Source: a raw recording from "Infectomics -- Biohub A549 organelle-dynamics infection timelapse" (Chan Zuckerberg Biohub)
The recording: live A549 human lung adenocarcinoma cells, dengue virus at MOI 5, well A4, on the Mantis label-free and light-sheet microscope. Left panel: fluorescence, green = SEC61B (endoplasmic reticulum), magenta = pAL40 (viral infection reporter). The record does not describe how pAL40 works; from general knowledge, flavivirus sensors of this kind are anchored in the endoplasmic reticulum and move into the nucleus once the viral protease cuts them. Right panel: label-free phase of the same field, one plane. 67 frames, 30 min apart, from 3 h to 36 h after infection (taking the archive's 'hours post perturbation' as the first frame); 0.227 µm per pixel. Fluorescence is a projection that may not span the whole cell depth, shown at gamma 0.7 with fixed contrast; the brightest parts can saturate. Bleaching, drift and focus are uncorrected.

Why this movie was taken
It is one of 45 dengue fields (five wells) filmed with this marker, alongside 9 uninfected fields (well A2), to follow organelles during infection. Fields of one well can overlap, so are not independent replicates. It was not chosen for its content and may be uneventful.

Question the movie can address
Do the endoplasmic reticulum, the infection reporter's brightness or location, and cell shape or number change over these hours, and if so when and in which cells?

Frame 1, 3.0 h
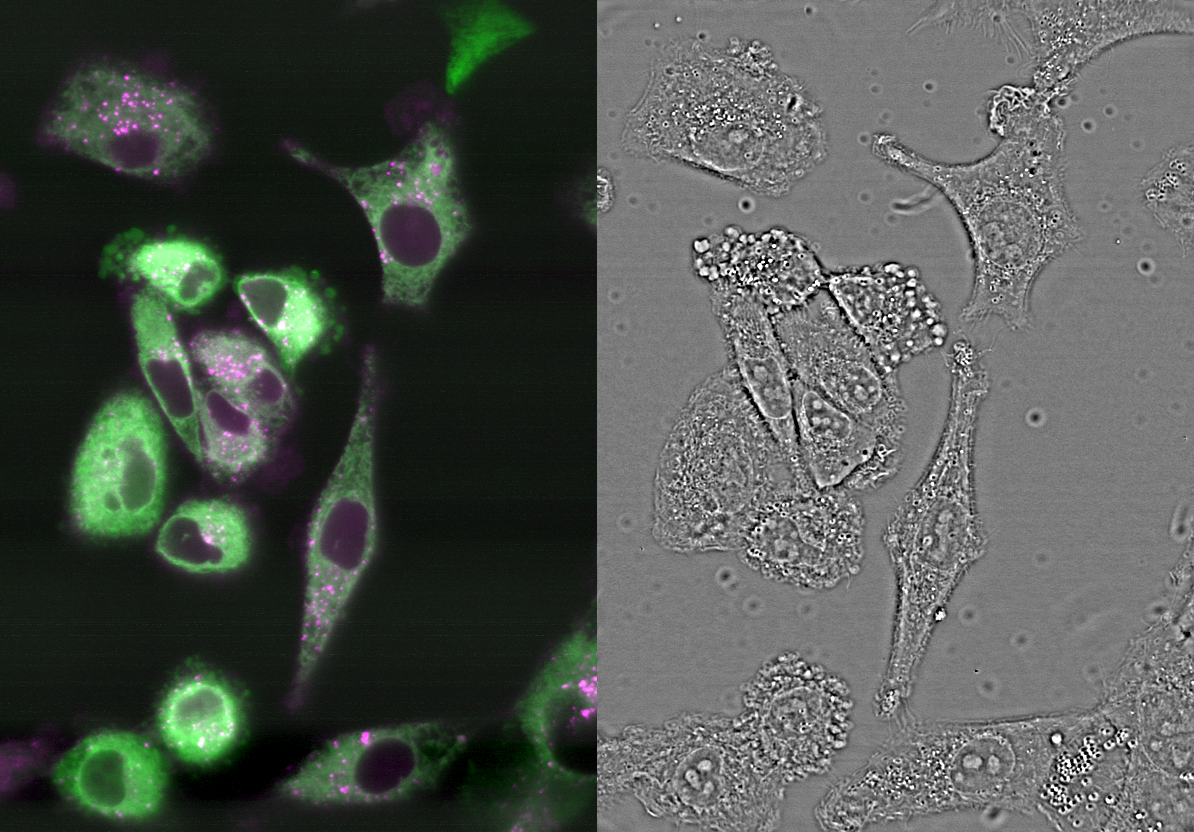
These A549 lung cells carry a tagged SEC61B, a subunit of the translocon that feeds new proteins into the endoplasmic reticulum, so SEC61B outlines both the nuclear envelope and the cytoplasmic network. Dengue depends on this organelle: from other work, its RNA genome is translated at ER membranes, the viral NS2B-NS3 protease cuts the polyprotein there, and replication takes place in ER-derived vesicle packets. If pAL40 is a protease-cut sensor, it should move from the ER into the nucleus once enough protease is made, so the film can time infection cell by cell against ER remodelling and cell survival.

At 3 h most cells look uninfected by this measure. pAL40 follows the same network and nuclear rim as SEC61B and leaves nuclei dim, as expected for an uncut, ER-anchored reporter. Its brightest signal is in cytoplasmic puncta, probably reporter in lysosomes or aggregates, or autofluorescence; uninfected cells carry them too. SEC61B level varies widely between cells, likely from uneven expression and cell thickness, and one SEC61B-positive cell at the upper edge has almost no pAL40. Several compact, SEC61B-rich cells already bear rounded surface blebs. Uninfected cells bear similar blebs at this time, so handling or normal cortical activity is more likely than the virus.

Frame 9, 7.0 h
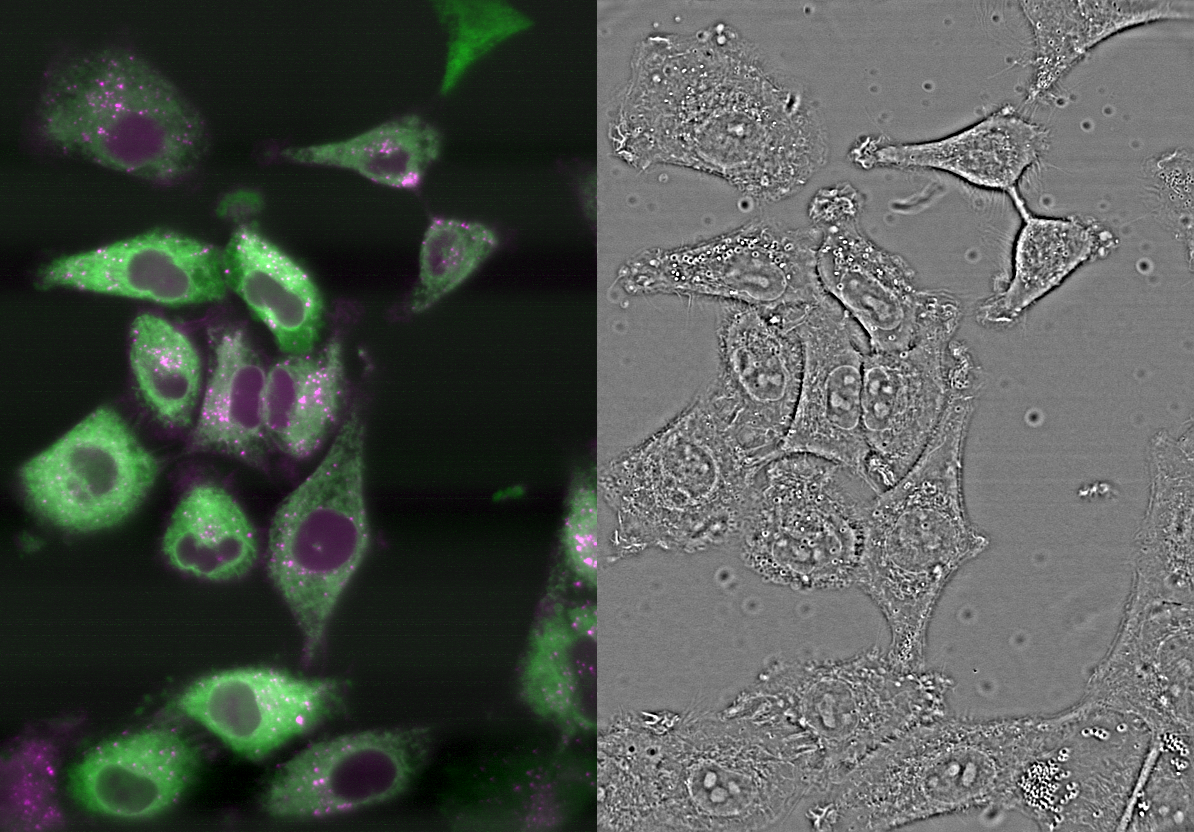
Dengue has not visibly disabled these cells: one divides and the blebbing cells recover. The stellate cell still has a round interphase nucleus at 5.5 h. By 6.5 h it has rounded up, and SEC61B is excluded from a dark bar across it, probably the condensed chromosomes, since the ER is generally kept out of the chromosome mass in mitosis. By 7 h two smaller daughters are respreading, still joined by a thin intercellular bridge, and each has inherited ER and pAL40 puncta.

The compact SEC61B-rich cells lose most of their blebs by about 5 h and flatten or elongate, as does the rounded cell near the lower edge. Their blebbing was therefore largely reversible, favouring recovery from handling or recent rounding over death.

pAL40 shows no convincing nuclear gain beyond baseline, so protease activity is probably still below detection. In the daughters, any nuclear signal needs caution, because envelope breakdown could let reporter in without cleavage.

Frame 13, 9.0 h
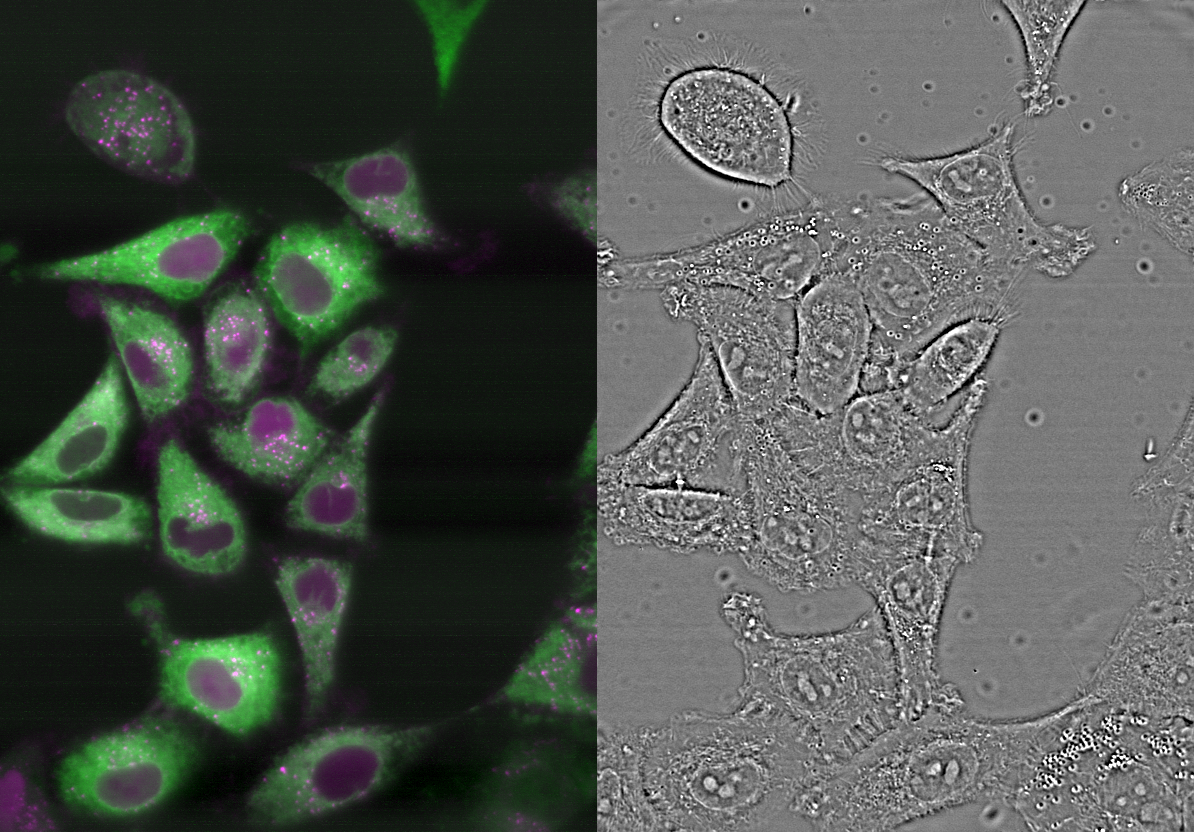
Division continues through this interval, so by 9 h dengue has not stopped these cells from cycling. The spindle-shaped cell and its SEC61B-rich neighbour across the cluster both round up by 8 h, with SEC61B excluded from a ragged central area that is probably condensed chromosomes. By 8.5 h each has become two respreading daughters with nuclear envelopes outlined again, showing how quickly ER membrane re-encloses chromatin. The earlier pair's bridge stretches at 7.5 h and is no longer visible at 8 h, probably severed. The large flat cell abruptly rounds at 9 h, trailing retraction fibres; mitotic entry is likely but unconfirmed.

The first reporter translocation is also appearing. In the SEC61B-rich cell near the lower edge, nuclear pAL40 rises by about two thirds between 7 and 9 h and overtakes the cytoplasm, without mitosis; the compact central cell's lobed nucleus is already about twice as bright as its cytoplasm. This fits early cleavage: a similar ER-anchored dengue sensor in U2OS cells begins to move at about 8 h [PMC9640912]. The SEC61B-rich daughters keep nuclei dark for pAL40, so envelope breakdown alone does not load the nucleus. No interphase ER remodelling is clear.

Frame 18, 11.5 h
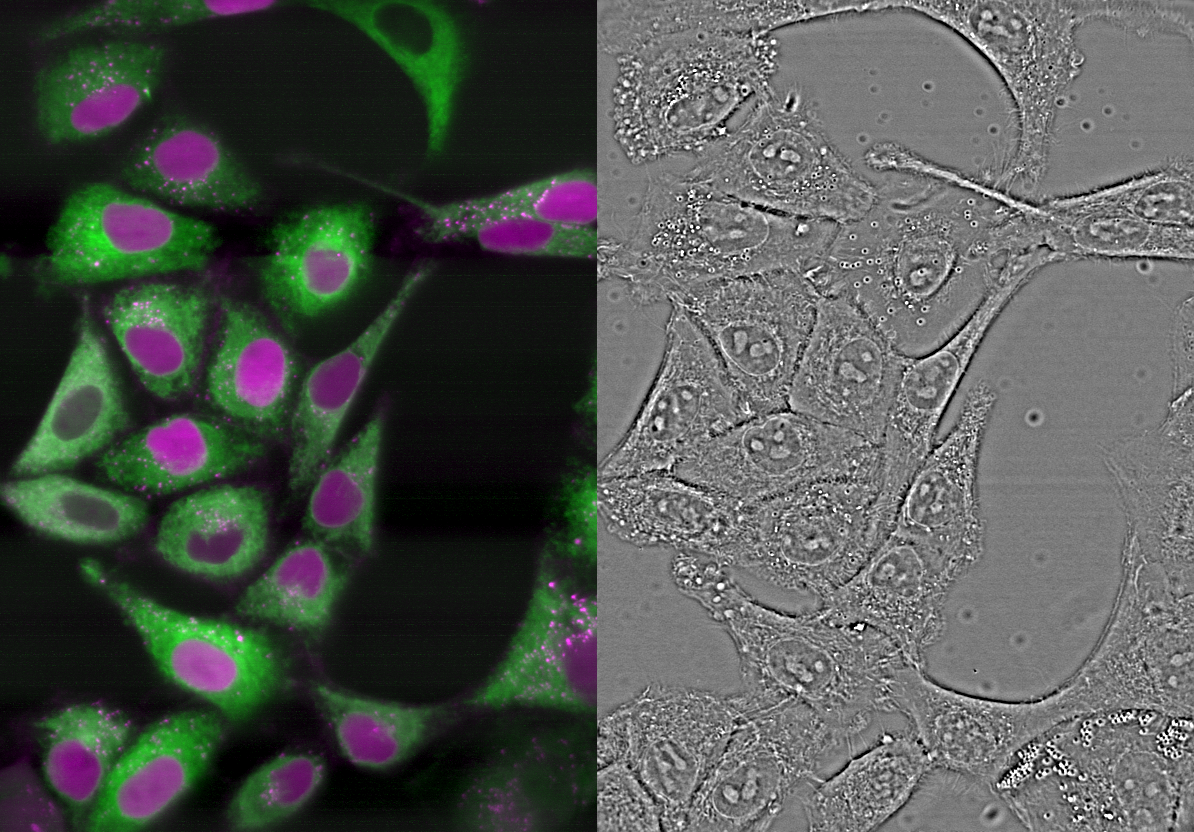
Many cells now shift pAL40 from the ER into the nucleus, the pattern expected if dengue protease is cutting the reporter free. The compact central cell with the lobed nucleus brightens steadily, its oval neighbour rises mainly between 10 and 11.5 h, and in both the diffuse cytoplasmic pAL40 falls several-fold below the nuclear level. That opposite change means relocation, not just more reporter or a better-placed nucleus. Uninfected fields keep dark nuclei and ER-bound pAL40 at these times, so the shift depends on infection; the cleavage itself is inferred. The paired SEC61B-rich daughters at the cluster's edge still have dim nuclei but plenty of cytoplasmic pAL40, so they are slower or uninfected, not short of reporter.

The large cell that rounded at 9 h was indeed in mitosis: it has two daughters by 9.5 h, whose initially faint nuclei fill with pAL40 as they spread. A lower cell rounds at 11 h, loses its nuclear pAL40, and by 11.5 h has two reporter-positive daughters. Envelope breakdown probably mixed freed reporter with the cytoplasm and nuclear import reloaded it. Dividing uninfected cells keep dark nuclei afterwards, so this reloading needs reporter that has already been released. The ER shows no clear remodelling.

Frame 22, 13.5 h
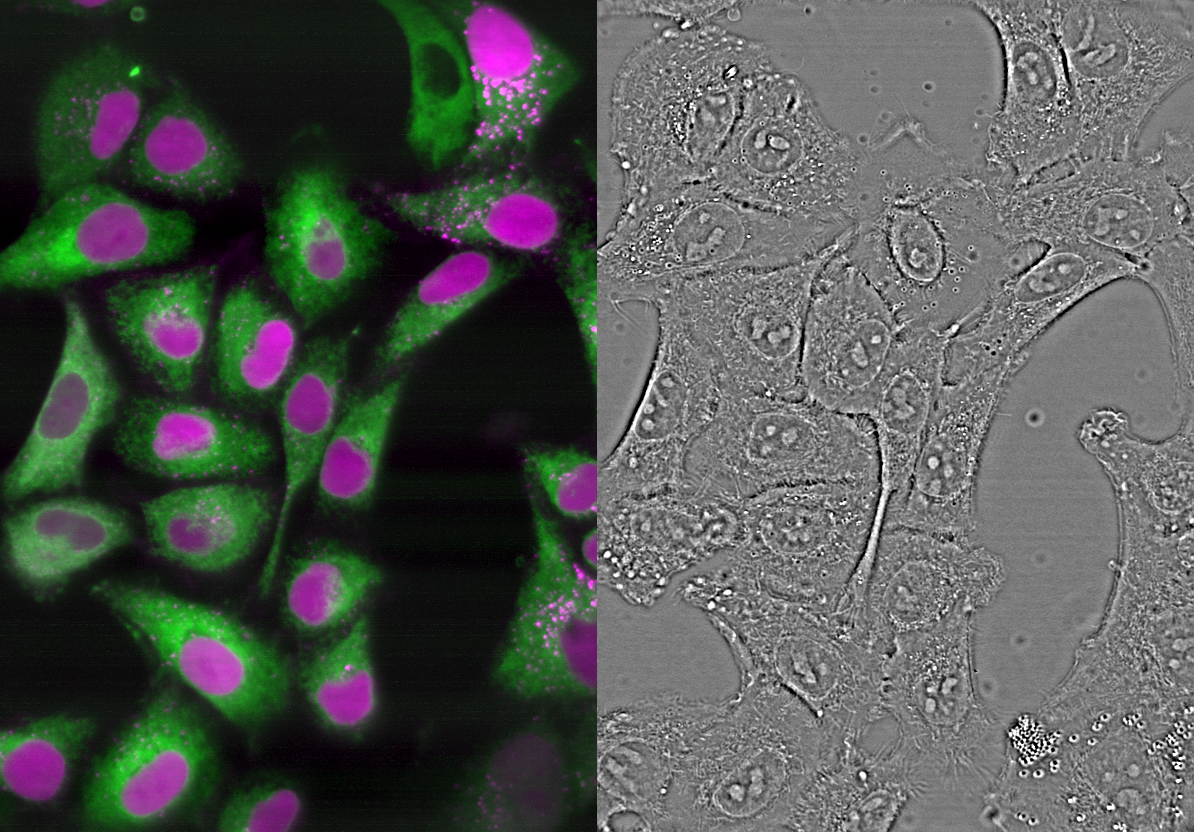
Nuclear pAL40 is now sustained in most cells while little diffuse signal remains in their cytoplasm, as expected if cleaved reporter keeps arriving and is retained. The oval cell's nucleus stays bright even as it becomes constricted at 13.5 h. The paired SEC61B-rich daughters no longer look entirely negative: their nuclei gain signal from about 12.5 h without rounding, so mitotic reloading is unlikely. That weakens "uninfected" and favours slow cleavage; uninfected cells show no such slow import. A motile cell with an intensely positive nucleus and many puncta enters beside a SEC61B-rich cell whose nucleus stays dark. That dark cell has almost no pAL40 in its cytoplasm either, so it lacks the reporter and cannot tell us whether it is infected; uninfected fields contain such cells too.

In several cells, SEC61B and puncta bunch beside or over indented nuclei. Dengue can reorganise perinuclear ER, but the upper SEC61B-rich nucleus indents, smooths and indents again, so nuclear shape change or overlap is as likely. The spindle cell retracts its long process and leaves a thin tail on the opposite side. A cell at the far edge rounds at 13 h and probably divides by 13.5 h. I see no death.

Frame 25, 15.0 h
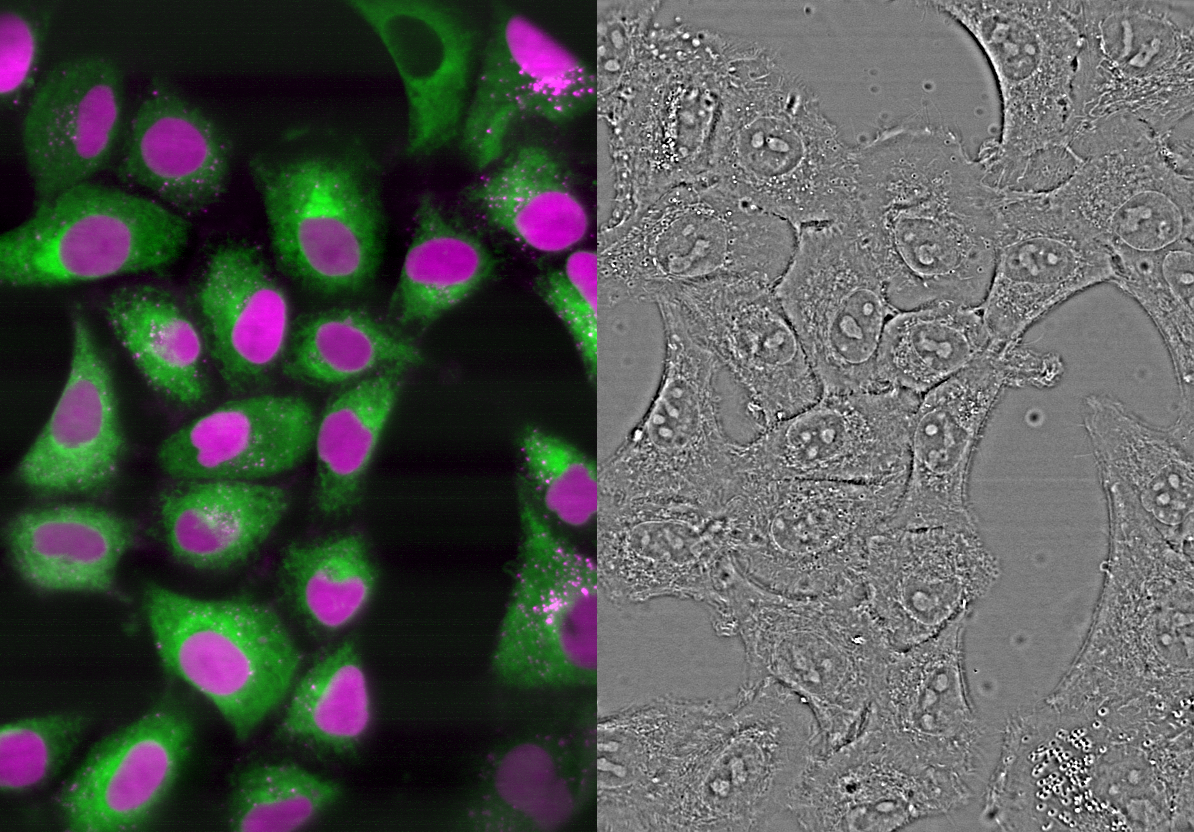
The slow pair of SEC61B-rich daughters is now joining the reporter-positive majority. Their nuclear pAL40 rises by about 70% between 13.5 and 15 h without either cell rounding, and in both it now exceeds the cytoplasmic level, as expected if ongoing cleavage supplies the nucleus. Because uninfected nuclei stay dark throughout, this makes them late, not uninfected. The SEC61B-rich cell near the upper edge keeps a dark nucleus and a cytoplasm without pAL40, so it is uninformative about infection.

SEC61B gathers into a dense cap beside the upper SEC61B-rich cell's nucleus as that nucleus smooths again. Local ER reorganisation by dengue is possible, but membrane stacking as the nucleus shifts could look the same. The oval cell's nuclear constriction resolves by 15 h, so it was reversible, not early fragmentation.

The spindle cell pulls in its thin tail by 14 h, probably through adhesion release and actomyosin contraction, and becomes a compact cell wedged among neighbours. I see no division or death.

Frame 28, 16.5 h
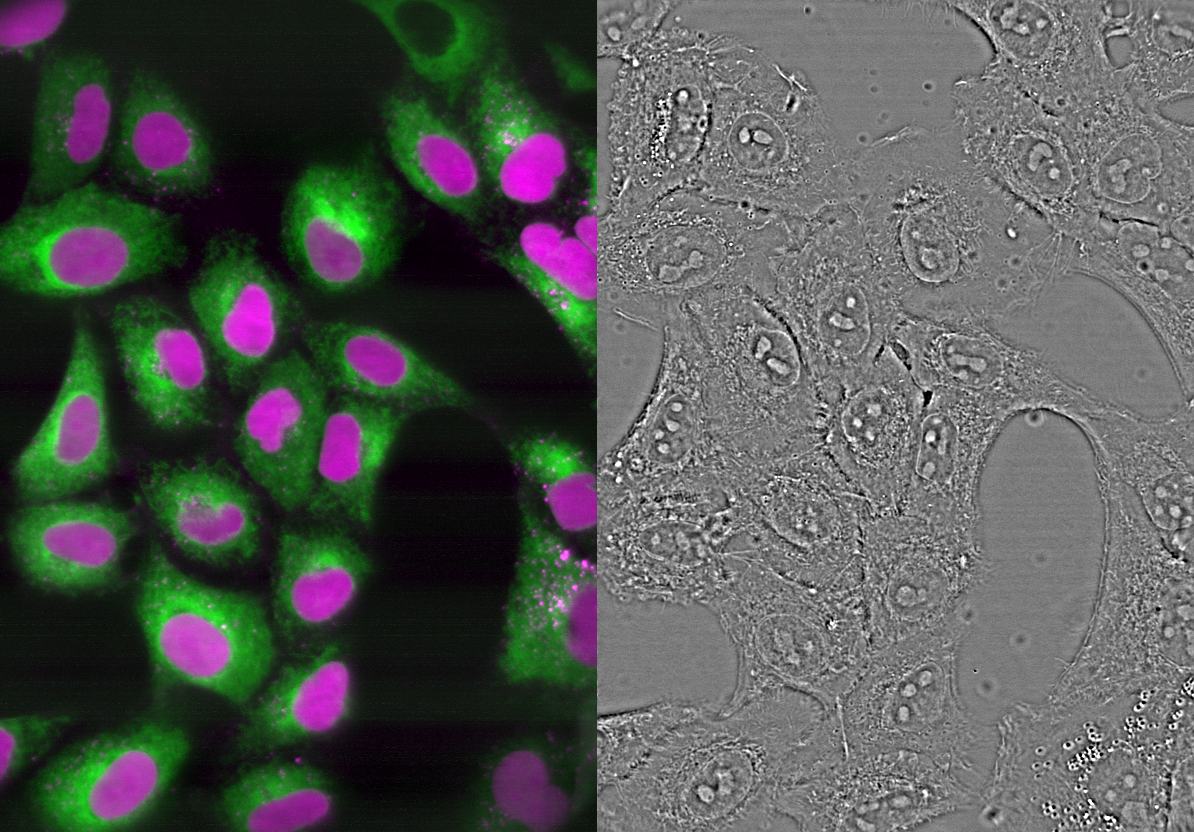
Cells with strongly nuclear pAL40 still migrate and remodel their adhesions, so a positive reporter does not yet mean failing physiology. One positive cell leaves the cluster's corner to join neighbours across the gap. Its body moves first, then its stretched tail shrinks to a knotted remnant at 16 h, containing a little SEC61B, and is gone by 16.5 h, probably through rear adhesion release and contraction. The compact positive cell it left behind pushes out a ruffling process that reaches the cell across the gap by about 16 h, then tapers into a bridge carrying ER at its base. The lobed-nucleus cell also reorients.

The upper SEC61B-rich cell's juxtanuclear cap persists, spreading over the nuclear edge by 16.5 h as the cell compacts. That persistence favours a real local ER accumulation, though compaction could stack ordinary membrane, and its neighbours show nothing so dense. Nuclear pAL40 is otherwise broadly sustained; the SEC61B-rich cell at the upper edge, which carries almost no pAL40, cannot report. I see no division or death.

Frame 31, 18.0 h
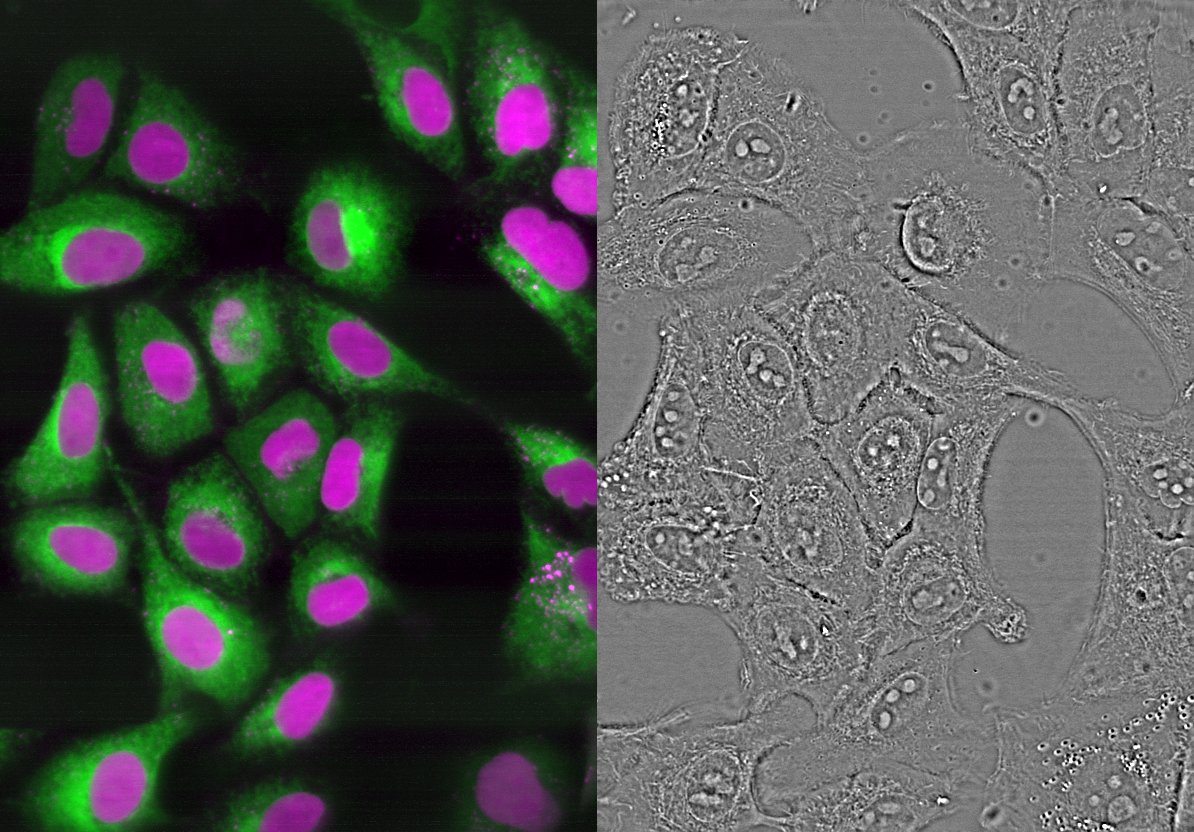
ER membrane is now concentrated beside the nucleus in many reporter-positive cells, and it deforms or overlaps several nuclei. Around a typical local SEC61B peak, the signal is about 2.2 times that of the surrounding cytoplasm at 16–20 h, against 1.6 before 8 h; uninfected fields stay near 1.5–1.6. Dengue-driven membrane accumulation is therefore plausible, and perinuclear ER brightening is reported in infected U2OS cells [PMC9640912], although more compact cells would also stack ER. The upper SEC61B-rich cell is the extreme case: its juxtanuclear cap shifts to the nucleus's flank by 17.5 h and becomes denser, while the nucleus narrows into a crescent against it.

The cell just below loses apparent nuclear pAL40 from 17.5 to 18 h as SEC61B signal spreads across its nucleus. It has not rounded and phase still shows an oval nucleus, so mitotic release is unlikely. A partial nucleus lower in the cluster did the reverse, becoming whole again by about 17.5 h. Tilt or vertical shift through a limited projection, with ER overlying the nucleus, probably explains both better than reporter export.

The cells remain mechanically active: one pushes a ruffled, SEC61B-poor knob into the gap by 17 h and holds it, probably by local actin assembly or blebbing. I see no division or death.

